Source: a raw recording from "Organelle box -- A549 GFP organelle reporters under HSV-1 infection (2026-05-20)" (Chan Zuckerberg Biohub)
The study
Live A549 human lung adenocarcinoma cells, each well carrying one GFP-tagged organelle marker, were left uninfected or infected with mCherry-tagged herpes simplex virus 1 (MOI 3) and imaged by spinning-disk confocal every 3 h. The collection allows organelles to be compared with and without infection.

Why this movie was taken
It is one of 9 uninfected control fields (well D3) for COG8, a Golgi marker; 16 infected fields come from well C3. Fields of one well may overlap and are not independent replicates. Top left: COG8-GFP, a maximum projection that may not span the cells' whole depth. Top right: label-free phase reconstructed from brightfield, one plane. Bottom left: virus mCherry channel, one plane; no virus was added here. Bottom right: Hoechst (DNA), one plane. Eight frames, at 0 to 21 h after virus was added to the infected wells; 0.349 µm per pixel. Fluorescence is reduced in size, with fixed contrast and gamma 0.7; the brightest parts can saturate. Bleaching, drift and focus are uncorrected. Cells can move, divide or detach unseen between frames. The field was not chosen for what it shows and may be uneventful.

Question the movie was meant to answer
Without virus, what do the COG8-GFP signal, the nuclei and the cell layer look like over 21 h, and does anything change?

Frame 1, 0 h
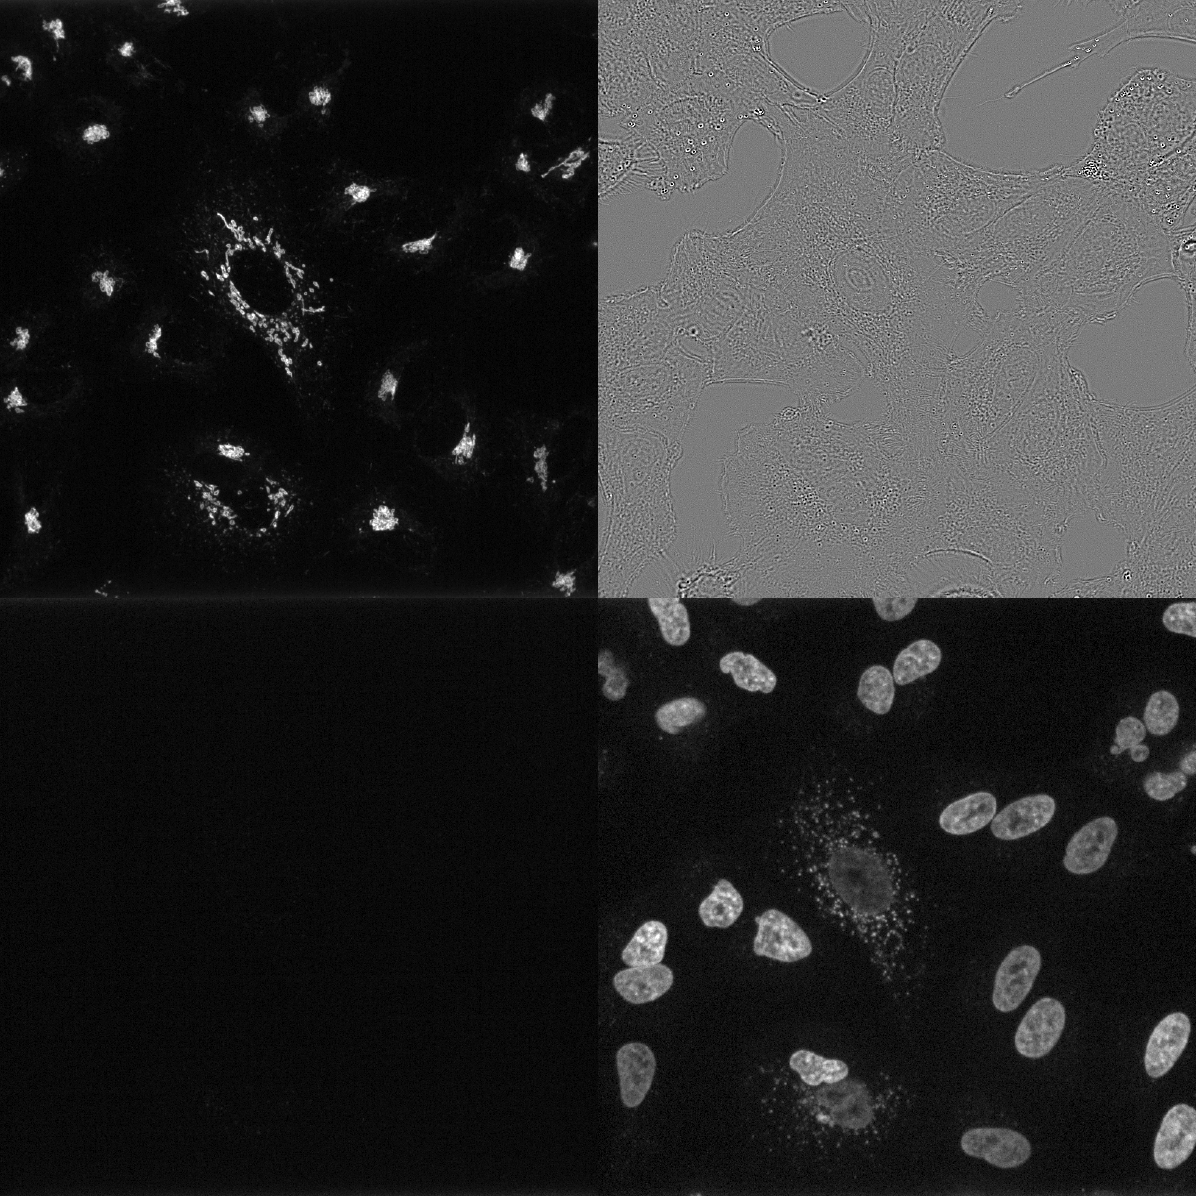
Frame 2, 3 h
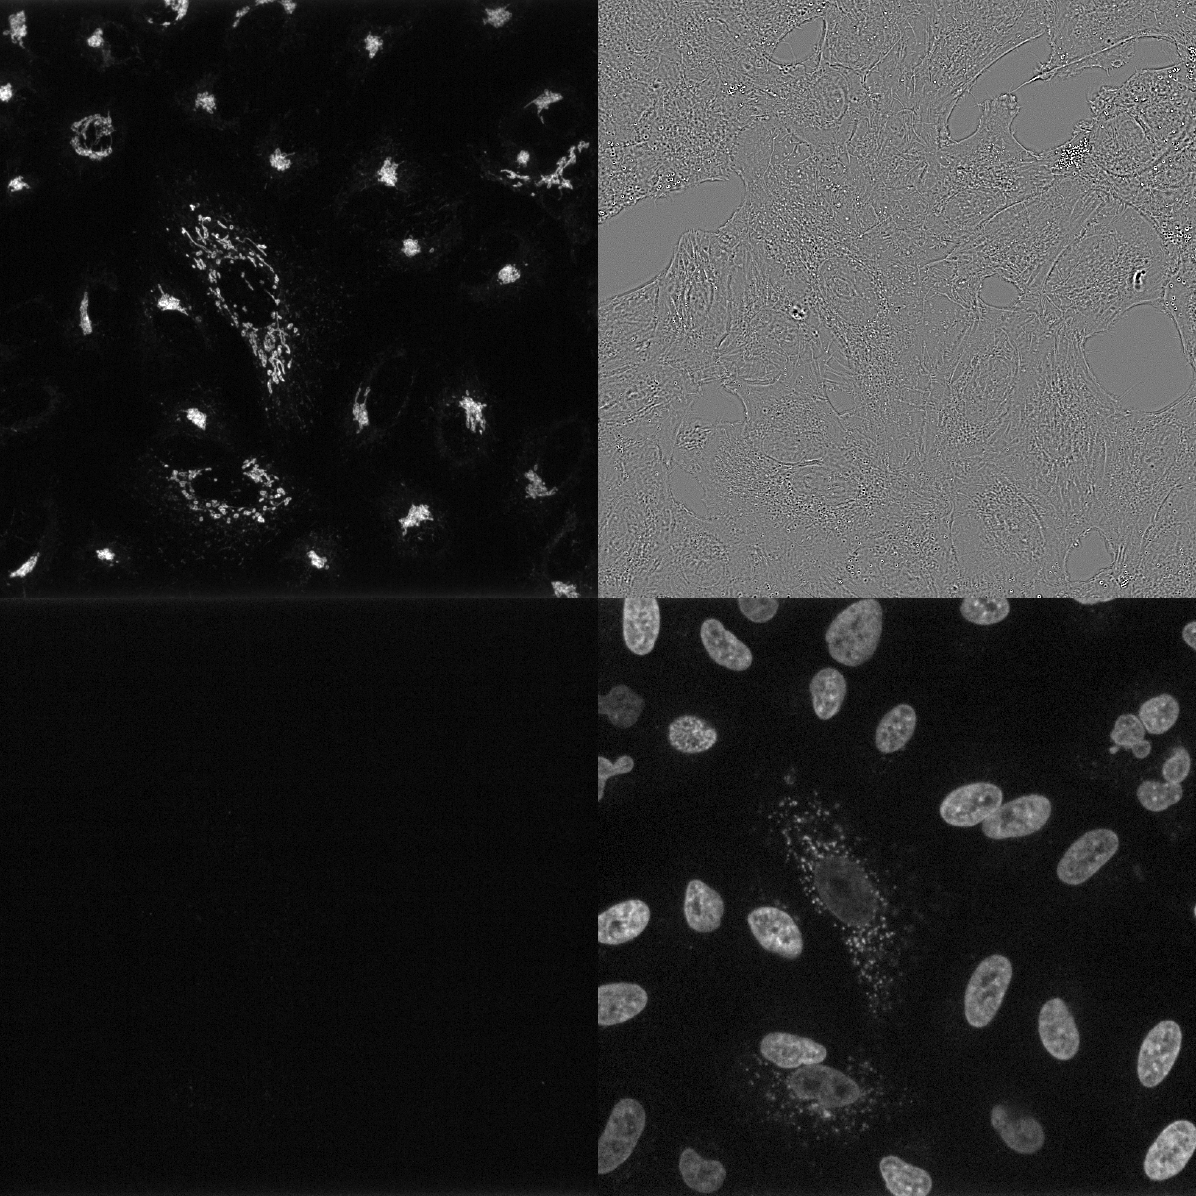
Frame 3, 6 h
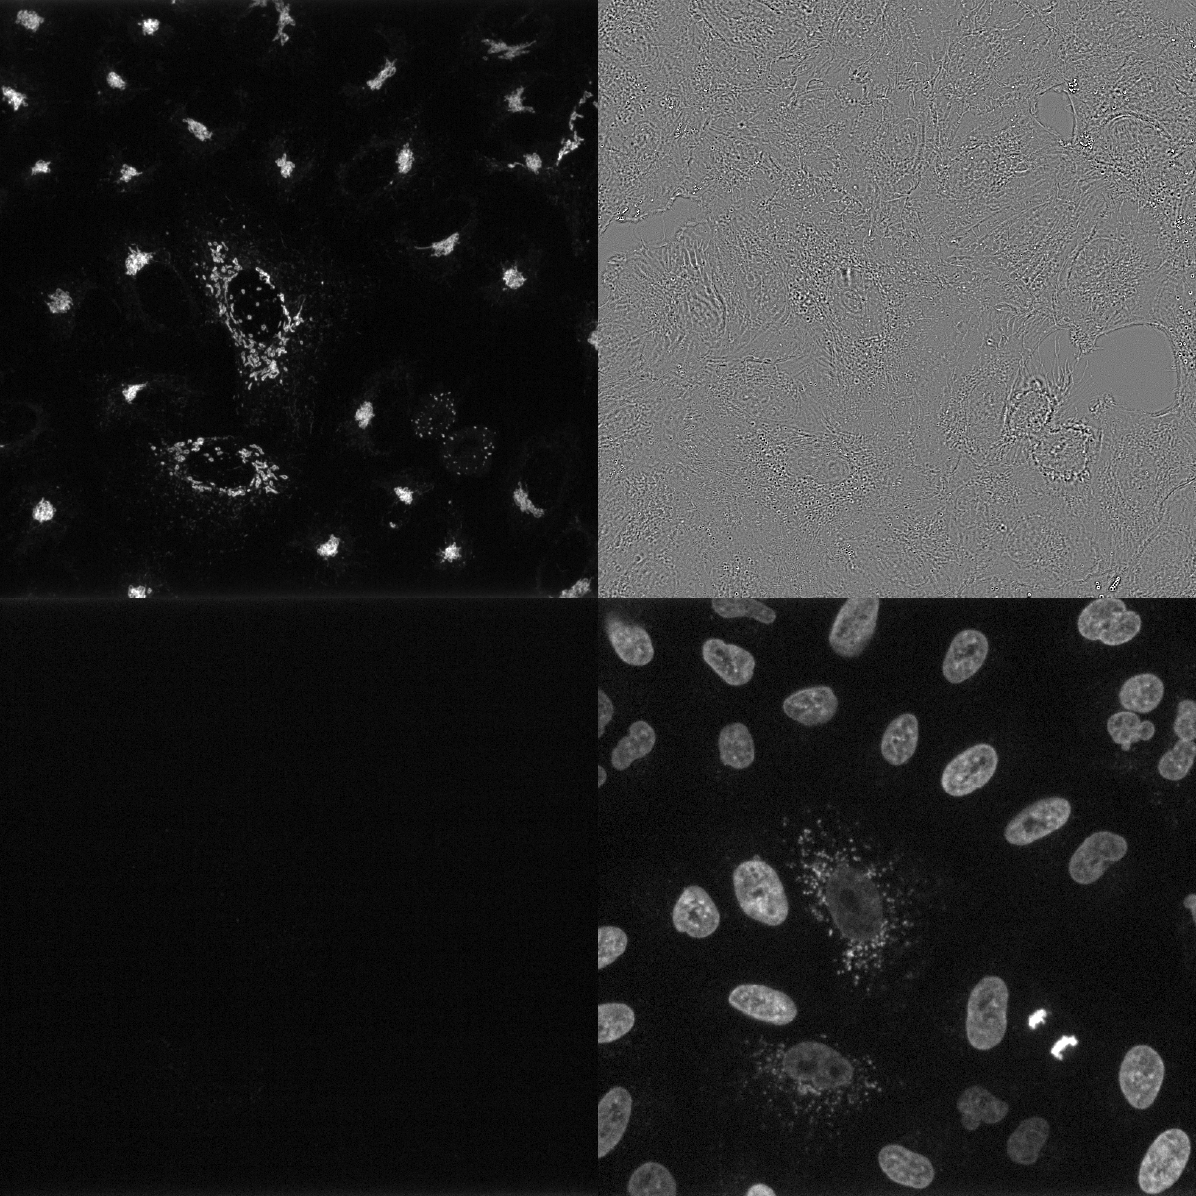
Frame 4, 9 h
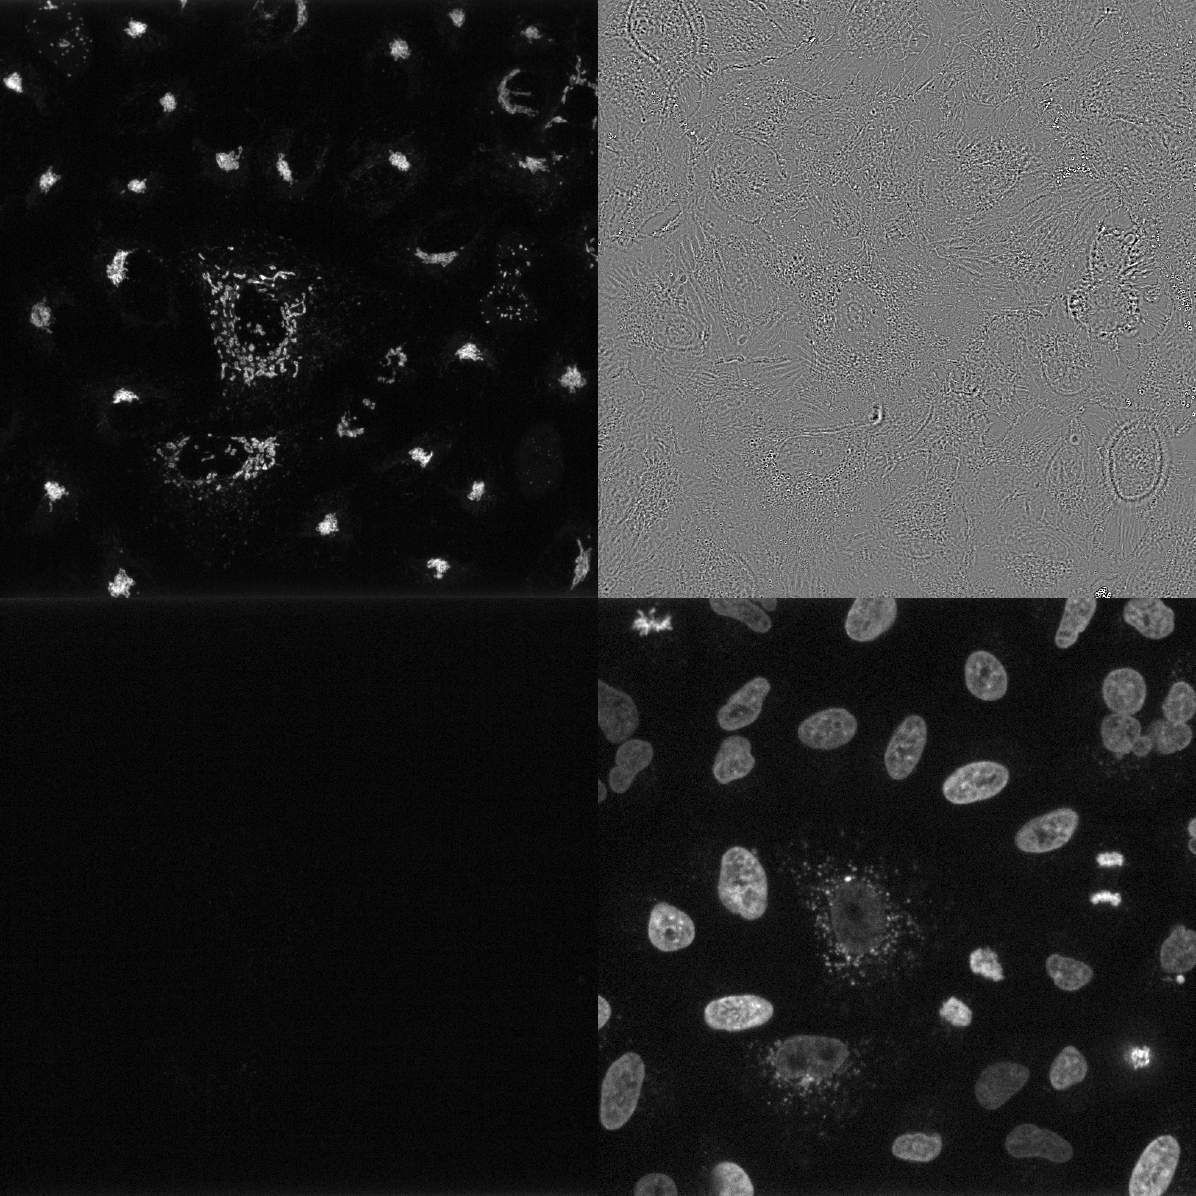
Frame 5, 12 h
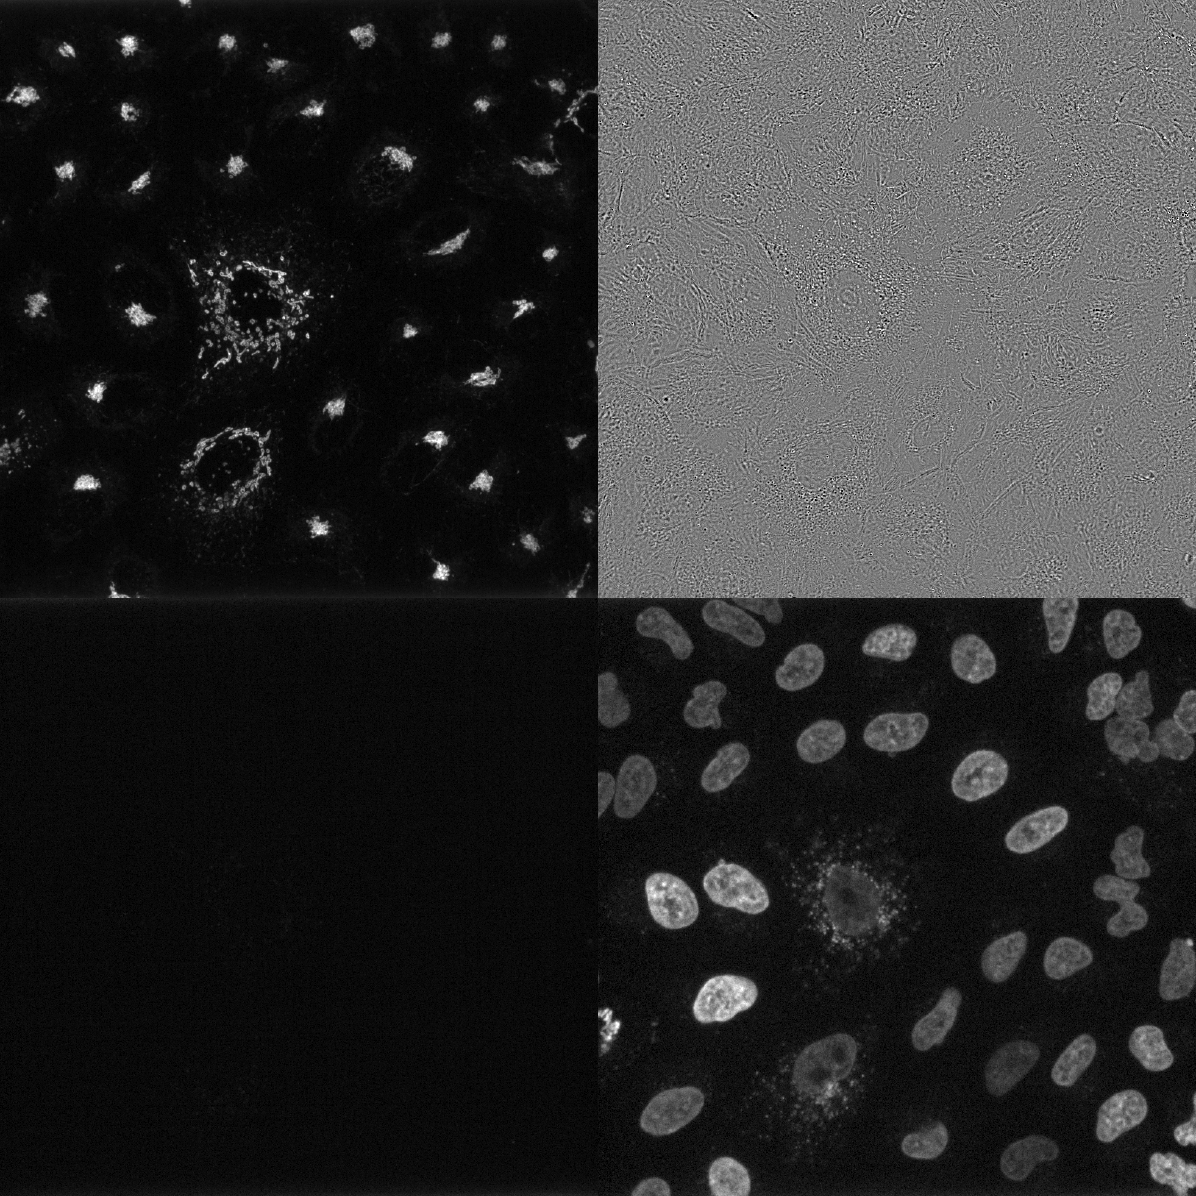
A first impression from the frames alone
Stable non-dividing state: scattered Golgi, dim nucleus, and abundant cytoplasmic Hoechst puncta. Frames: two cells keep scattered COG8, dim nuclei and many cytoplasmic Hoechst puncta for 21 h and never visibly divide, while most neighbours have compact Golgi and many divide. Three traits persisting together argues against brief mitotic dispersal or momentary stress. Inference: senescence, polyploidy, lysosome expansion, altered mitochondrial DNA, or changed dye handling. n=2, and notes from other fields of this well say Hoechst puncta can also surround bright nuclei, so the traits are separable.

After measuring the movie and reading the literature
Two large cells with persistently scattered Golgi
In one field of uninfected lung-cancer cells, two unusually large cells kept a scattered Golgi, a pale nucleus and many small glowing granules for 21 hours with no division seen, which could mean a senescent-like or giant-cell state, but that was not tested.

The tests that would name this state (SA-beta-gal, p21, EdU, DNA content, lysosome and mitochondrial-DNA stains, an unstained control) could not be run, so what follows separates appearance from cause.

Two of the cells in this uninfected field, in 8 of 8 frames, hold their COG8-labelled Golgi as elements all round the nucleus, with pale nuclei and many cytoplasmic Hoechst puncta. Golgi fills at least 0.81 of angular sectors against a median of 0.19-0.31, and the two cells have the densest puncta in frames 1-7. The central nucleus is 2.3-3.2 times median area and 0.36-0.61 of median brightness. The lower one is less striking, only eighth dimmest of 30 at 15 h. No division was seen in either at 3-h sampling, while scored nuclei rose from 18 to 46.

Without virus, the mCherry channel shows faint granules: 65 of 76 strong spots, summed over frames, lie around these two cells. Red occurs at Hoechst-positive pixels and not at Golgi-only pixels, and bright nuclei give almost none, so bleed-through is unlikely. Lysosomal, partly autofluorescent granules are a reasonable inference. Against this, 25 of 60 spots also touch Golgi, where about 14 are expected; red at puncta falls over time while puncta multiply; and other cells' puncta carry weaker red, a few as strong.

The three traits are not generally linked. In four uninfected fields, puncta density does not rise as nuclei dim (rho -0.08, 0.00, +0.24 at 0, 9, 21 h), and its link with Golgi spread is weak. None of the three other uninfected fields showed the persistent combination, although only these two cells were fully tracked and D3_7 scores loosely at single times. There, a dim, punctate cell with an extended Golgi is replaced between 9 and 12 h by two similar nuclei with compact Golgi, most simply a division not itself seen. In D3_3, ring-like Golgi and puncta surround bright nuclei. In C3_3 at 0 h, spread Golgi, puncta and red spots occur with a bright nucleus, although virus inoculum could supply red.

Projection can hide Golgi connections and depth, and a single Hoechst slice can distort brightness, but neither makes one compact Golgi appear on all sides.

Enlarged senescent-like or polyploid cells are my preferred reading, at about 50%. The nearest opened paper reports dispersed Golgi in fixed senescent fibroblasts (PMC4661525). What remains is its 21-h persistence in two live, untreated A549 cells: a modest new case of a known kind.

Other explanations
1. Just large, flat, possibly polyploid interphase cells, without senescence: area x mean is about 1.0-1.8 x median in A and GFP rises with nuclear area (rho 0.63-0.73). Against: across cells larger nuclei are brighter, not paler (rho 0.35-0.44). 25%; overlaps the favoured class.
2. Hoechst handling (efflux or trapping in acidic organelles): fits pale nucleus, bright puncta and the rise of puncta in every field. Alone it does not explain Golgi or red signal. 12% as sole cause, likely contributory.
3. Mitochondrial DNA as main puncta source: fits size and number; does not predict red. Not stained for. 8%.
4. Pre-existing different clone or cell type: untestable here. 5%.
5. Focus, bleed-through, drift or repeated frames as the whole explanation: below 3%; neighbours are sharp in the same plane and the frames differ.
6. Mitotic or brief stress dispersal: disfavoured by interphase nuclei and scattered Golgi in all 8 frames, although 3-h gaps are unseen.

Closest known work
Nearest: PMC4661525 (passages opened): Golgi dispersed in senescent TIG-1 fibroblasts. Same: dispersed Golgi in non-proliferating cells. Differs: fixed fibroblasts, replicative senescence; no granules or pale nucleus in passages read. Left as new: persistence over 21 h in two live, untreated A549 cells, together with large pale nuclei and puncta.
PMC9406876 (passages opened): live senescent cells are enlarged and autofluorescent. Differs: best band 480-560 nm with very low signal in other bands, which does not directly support our red signal; MearF, HUVEC, MSC, HuDe, no Golgi.
PMC6199859 (passages opened): staurosporine-induced flat, polyploid, non-dividing A549 giants. Differs: drug-induced; no Golgi in passages read.
PMC9101266 (passages opened): slow-cycling subpopulations in non-irradiated A549/H1299; giant cells after irradiation. No Golgi or granules in passages read.
Abstract openings only: PMC7674423 (Hoechst is protonatable with environment-dependent emission); PMC10864233 (review of Golgi fragmentation).

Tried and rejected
Area x mean as DNA content: rejected, single slice. Puncta simply being Golgi: not supported (GFP at puncta is near or below the shifted control in most frames, though higher in main at 0-6 h). Bleed-through from GFP or Hoechst as source of red: disfavoured. Field overlap: best matches r 0.51-0.73 only in small corner or edge regions; no large overlap, small overlap not excluded. Phase gave granular texture but no usable cell boundary. One script stopped in its summary; its saved table was used.
Raw-data check: the GFP maximum projection compresses depth, so elements 'over' the nucleus may lie above or below it, and connections between elements may be missed. It cannot turn a single compact Golgi into elements on all sides, but 'separate' and 'ring' are descriptions near the resolution limit. Single-plane Hoechst can alter nuclear area, brightness and puncta count. Gamma was inverted approximately. No averaging was applied to the movies. Three-hour sampling can hide events.

